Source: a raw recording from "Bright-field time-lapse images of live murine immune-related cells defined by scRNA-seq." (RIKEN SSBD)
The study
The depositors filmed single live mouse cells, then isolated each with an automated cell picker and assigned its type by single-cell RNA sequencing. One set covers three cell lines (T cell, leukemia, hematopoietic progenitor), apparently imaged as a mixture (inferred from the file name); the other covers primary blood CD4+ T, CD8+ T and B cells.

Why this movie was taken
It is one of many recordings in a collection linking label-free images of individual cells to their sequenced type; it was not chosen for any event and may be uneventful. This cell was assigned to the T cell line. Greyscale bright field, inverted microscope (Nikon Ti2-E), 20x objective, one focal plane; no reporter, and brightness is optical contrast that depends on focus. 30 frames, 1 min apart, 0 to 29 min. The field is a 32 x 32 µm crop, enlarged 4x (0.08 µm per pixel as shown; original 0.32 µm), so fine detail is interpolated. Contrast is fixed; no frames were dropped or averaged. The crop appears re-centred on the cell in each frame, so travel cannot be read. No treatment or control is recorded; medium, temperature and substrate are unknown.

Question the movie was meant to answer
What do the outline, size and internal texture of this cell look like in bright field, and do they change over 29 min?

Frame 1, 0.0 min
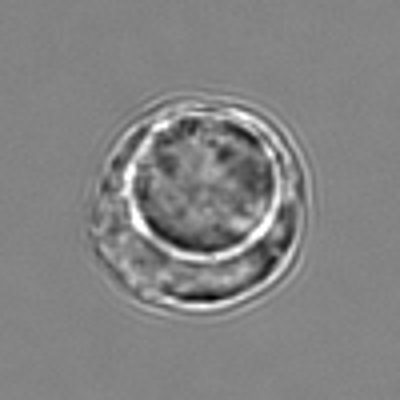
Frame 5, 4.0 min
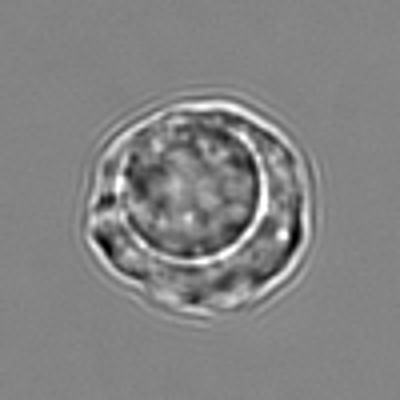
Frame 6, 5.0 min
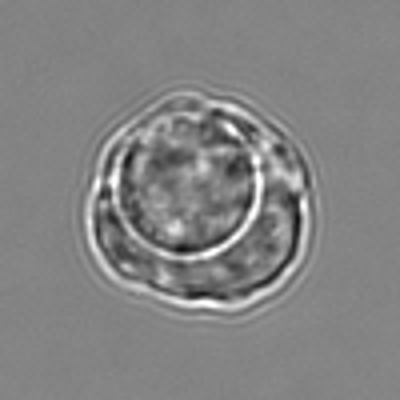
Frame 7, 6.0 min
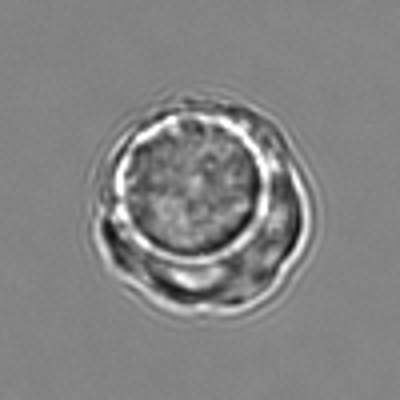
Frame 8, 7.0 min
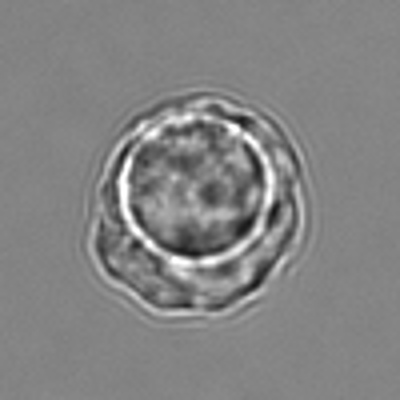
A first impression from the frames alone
A cell-sized, sharply bounded sphere stays round inside an active cell: possible cell-in-cell structure. Seen: through 29 min of lobing, flattening and pinching of the outer cell, the sphere stays circular and about 12 µm wide. Its edge is bright outside and dark inside, like the cell's own outer edge, and the earlier summary says three other cells of this line lack such a boundary. Known: cells can be enclosed by neighbours (entosis, cannibalism), and the host nucleus is then often pushed aside into a crescent. Inference: if this is an enclosed cell, the host nucleus should lie in the 4-5 µm thick crescent, and the crescent's later migration would partly be that nucleus moving. An unusually dense nucleus in a swollen or stressed cell remains the main alternative. The reading matters for the dataset, because one picked object could contain two transcriptomes, possibly from two of the mixed lines.

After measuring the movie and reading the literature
A round, sharp-edged compartment inside one T-line cell
One of four filmed mouse T-line cells carries a round internal body about 11-12 micrometres wide in all 30 frames; its edge is sharper than expected of an ordinary nucleus, but no test available here can decide between a giant fluid vacuole, a swallowed cell and an unusual nucleus.

One of four T-line cells, and one of six cells examined, contains a sphere that stays round while the cell around it ruffles and flattens. The ring was fitted in all 30 frames at 11.4-11.8 um, nearly circular and off centre, with the crescent turning from below to lower left. None of the five other movies shows such a body. The observation is confirmed; what the sphere is cannot be settled here. DNA dye, membrane or fluid dye, a focal stack and the transcriptome are the needed tests, and none is available.

What is seen: the sphere's edge contrast (141) is in the range of cell-to-medium edges (101 here, 102-150 elsewhere). In a wave-optics model, nuclei differing from cytoplasm by 0.003-0.006 in index are barely outlined, and measured nucleoplasm is slightly less dense than cytoplasm. An ordinary nucleus is thus unlikely; a dense nucleus in very dilute cytoplasm still fits the profile.

The first reader read the bright-outside, dark-inside edge as cell-like. That does not follow: near focus, a fluid vacuole has the same polarity. Two measurements lean toward a low-index boundary, weakly. Brighter or wider outer edges go with a weaker sphere ring (rho -0.40 to -0.48), but only in four of nine pairs, none surviving correction, with trough measures null; a swallowed cell with a watery gap predicts this too. Texture over the sphere is 0.71 of the crescent's, just above simulated vacuoles (0.4-0.68) and below most filled bodies, but the model assumed equal granularity, and the sphere's absolute texture is within the range of whole cells elsewhere. No nucleus was recognised in the sphere or the crescent, so neither a displaced host nucleus nor a second nucleus is shown.

The cell exceeds two T-line peers by roughly the sphere's volume, compatible with added fluid, an added cell, or cell-cycle size.

Projection matters: this is one focal plane, re-centred and interpolated fourfold. Interpolation or cropping cannot make the ring, since movies processed alike lack it, but projection could hide an incomplete enclosure, because the two edges merge on the thin side. Averaging could also blur a moving nucleus.

I put a giant vacuole at 45%, an enclosed cell at 30%, an unusual nucleus at 17%, overlap at 7%. The nearest opened paper describes giant unilocular vacuoles in suspended epithelial cells with disrupted actin; entosis gives a round inner cell and crescent host nucleus. What might be new is the lineage and the absence of a recorded drug. Cause and mechanism are untested. The record mentions none of this.

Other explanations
Enclosed cell (cell-in-cell), about 30%. For: round 11-12 um body with granular interior; cell-like edge; larger total volume; a 0.2-0.4 um watery gap reproduces the one-sided ring at foci 0 to +1 um and so the same focus coupling; a 0.8 um gap also spans the texture ratio (0.88 to 0.41 at foci 0 to +1). Against: no two nuclei seen; at foci -1 and below the thin-gap models give a dark trough outside too, which the data lack; thin-gap texture 0.93-1.3; no entry, blebbing or shrinkage filmed.
Nucleus, dense in dilute cytoplasm or otherwise unusual, about 17%. For: size is plausible for a lymphoid nucleus (inference), it is the only nucleus-sized object, and the dense/dilute model reproduces the profile at foci -4 to -1. Against: needs an index step near that of cytoplasm to medium; nucleoplasm was measured slightly less dense than cytoplasm in human lines; predicts positive focus coupling (data weakly negative); not seen in the 3 other T-line cells.
Two stacked or overlapping cells, about 7%. Complete enclosure is unresolved on the thin side. Against: the sphere never visibly protrudes in 30 frames.
Display, interpolation or crop artefact, about 1%: ring moves with the cell and is absent from 5 movies processed alike.

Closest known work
Nearest opened: PMC11542918 (passages): giant unilocular vacuole occupying most of a suspended cell, found during entosis work and distinguished from it because no cell is inside. Same: detached cell, one very large round compartment, entosis as look-alike. Differs: shown with dyes and electron microscopy, in human mammary and secretory-tissue lines after actin disruption; lines from other tissues did not form it. Left as possibly new: such a vacuole in a mouse T line with no recorded drug, which is not demonstrated here.
PMC5624876 (opened, passages): entosis in A431/MCF7; round inner cell close against the vacuole, crescent host nucleus at the periphery. Differs: adherent epithelial lines, nuclei demonstrated.
PMC3674356 (opened, passages): cell-in-cell review including lymphocytes; its references include emperipolesis in leukemia and lymphoma.
PMC8325834 (opened, passages): leukocytes engulfed by other lines at 1-8%; leukocytes are targets, not hosts.
PMC7732746 (opened, passages): nucleoplasm less dense than cytoplasm; bears on the nucleus rival.
PMC4329815 (not opened; search abstract): macropinocytic vacuolization, methuosis.

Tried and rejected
Polarity alone as proof of a dense body: rejected, a vacuole near focus gives the same polarity. Texture rotation: best-rotation correlation at lag 1 (0.26) equals lags 10-15 (0.23-0.26), uninformative. Small-shift texture persistence does not differ from other cells (0.26 versus 0.24-0.30; lag 10 similar). Central-box persistence 0.45 is contaminated by the ring. Mean level (sphere -3.4, crescent -9.0) was not used, being focus dependent. The first polar script failed. Detector score alone does not separate movies, as it locks onto outer-edge pieces elsewhere. other4's size is ignored because its mask includes an attached neighbour.

